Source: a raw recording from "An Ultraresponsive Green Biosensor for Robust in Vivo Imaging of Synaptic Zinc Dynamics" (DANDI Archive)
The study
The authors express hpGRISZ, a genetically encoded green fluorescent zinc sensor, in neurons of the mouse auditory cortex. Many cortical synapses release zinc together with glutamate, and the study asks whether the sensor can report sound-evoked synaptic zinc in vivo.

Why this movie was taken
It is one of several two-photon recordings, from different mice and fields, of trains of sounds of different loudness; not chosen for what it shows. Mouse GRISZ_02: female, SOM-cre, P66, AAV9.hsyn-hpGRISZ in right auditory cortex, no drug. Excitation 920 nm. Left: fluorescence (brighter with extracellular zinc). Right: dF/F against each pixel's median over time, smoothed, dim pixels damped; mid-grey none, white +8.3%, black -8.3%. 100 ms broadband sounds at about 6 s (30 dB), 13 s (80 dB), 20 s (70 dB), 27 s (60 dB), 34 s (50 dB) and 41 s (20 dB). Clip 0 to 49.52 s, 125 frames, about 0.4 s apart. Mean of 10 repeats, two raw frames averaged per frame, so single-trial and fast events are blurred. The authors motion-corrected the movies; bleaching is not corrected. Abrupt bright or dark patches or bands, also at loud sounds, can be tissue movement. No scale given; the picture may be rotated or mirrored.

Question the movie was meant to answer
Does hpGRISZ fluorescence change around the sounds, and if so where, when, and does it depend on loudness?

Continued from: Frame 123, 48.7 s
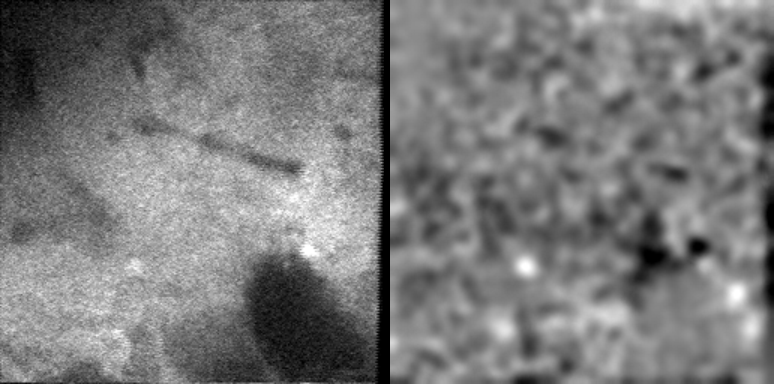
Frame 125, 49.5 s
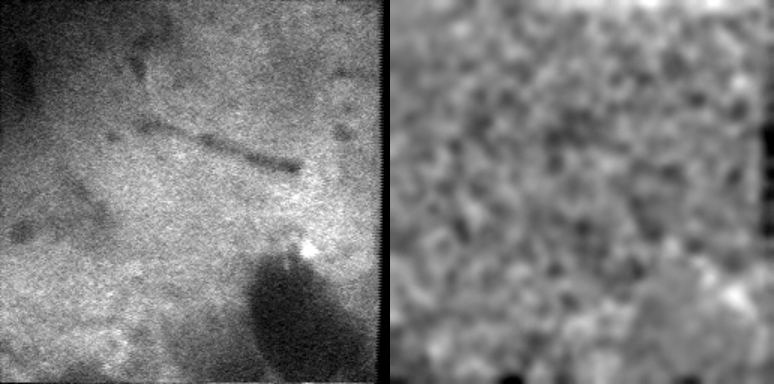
The cortex settles within about 0.4 s of the 48.7 s slip, and the recording ends with the neuropil near rest. By 49.1 s the dark spots at the large vessel's tip are gone, and so is the small bright structure beyond its flank, in the fluorescence as well as in dF/F. Zinc clearance could dim that spot, but it would not refill the darkened tissue at the same moment, so a bright structure passing through the focal plane remains the better reading.

A modest bright patch persists along the large vessel's rim opposite that flank, and the dark field-edge strip only shortens by 49.5 s. Both lie on steep brightness edges, so a small residual offset or vessel pulsation probably explains them.

The rest of the neuropil shows only mottle more than 8 s after the last sound. This recording therefore ends without a zinc signal separable by eye from movement, which neither shows nor rules out small or brief synaptic release.

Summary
Neurons in this auditory cortex carry hpGRISZ throughout a dense neuropil, while blood vessels remain dark gaps. Known biology predicts that sound-driven glutamatergic terminals loaded by ZnT3 release zinc, brightening nearby sensor until the zinc is cleared. Here the neuropil mostly stayed near rest, with noisy mottle in dF/F and a slow dimming of about 1-2%, probably bleaching. After the 30 dB and 20 dB sounds nothing stood out. The strong changes were abrupt: at 80 dB (13.2 s), 70 dB (20.4 s) and 60 dB (27.2 s), with a weak, brief disturbance after 50 dB (34.3 s), but also away from sounds, around 4.0, 39.1-39.5 and from 45.5 s. Most paired brightening with darkening, and vessels paled, shifted or appeared, so the tissue was probably moving. Signal and anatomy usually recovered together within 0.4-0.8 s. After 80 dB the large vessel's flank stayed about 5% bright, peaked near 8% at 14.4 s and was back by 15.2 s; after 45.5 s recovery took about 3 s, with relapses. A further slip at 48.7 s soon subsided, and the neuropil ended near rest.

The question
Partly. Fluorescence does change around the louder sounds: around the large vessel at 13.2 to 14.8 s, along the capillary and its branch at 20.4 s, as a band at the dim tissue's border at 27.2 s, and faintly at 34.3 s. No comparable change accompanies 30 or 20 dB. That apparent loudness dependence is better explained by movement, because vessel anatomy changes or neighbouring neuropil darkens, and similar patches occur without sound (4.0, 39.5, 45.9 s). The flank brightening that outlasted the sharp anatomy at 13.6 s sat where movement recurred. Averaged over the neuropil away from the large vessel, no sound produced a clear rise in the following second or two; the ordinary wander was about 0.15%, so a shared, lasting rise of half a per cent should have shown. After 70 dB this average dipped instead, and a small swell around 20 dB began before the sound. Smaller, briefer or synapse-sized zinc release, and its dependence on loudness, are neither shown nor excluded.

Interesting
First, the movements come in two forms. At 80 and 60 dB the change starts at a straight front partway through the line-by-line scan, as if the brain jerked at a fixed moment after each sound; in two other mice of this dataset the disturbance at these sounds likewise begins partway through the scan. The later or sound-free shifts (4.0, 14.4, 39.5, 45.9 s) are smooth and repeatedly darken the large vessel's tip while brightening its flank. The vessel may channel how the brain deforms. I am fairly sure of the movement, less of the vessel's role, and one large trial could dominate an average. Single-trial volumetric imaging with body tracking and a zinc-insensitive red label would test this.

Second, clear shifts accompany the three loudest sounds and a weak one follows 50 dB. In other mice 80 dB tones reliably evoke whisking with whole-body twitches, and weaker movements reach down to 50 dB (PMC13326863), so this could be a graded startle. With one presentation position per level, loudness and order are confounded. Randomised levels with a motion sensor would separate them.

Third, a compact, very bright spot sits at the large vessel's tip, fading clearly only at 13.2 s and returning with focus. It may be sensor-rich neuronal membrane or an autofluorescent perivascular cell; I cannot tell which. Spectral imaging, a macrophage marker and uninjected controls would help, and a zinc chelator would test whether it depends on zinc.

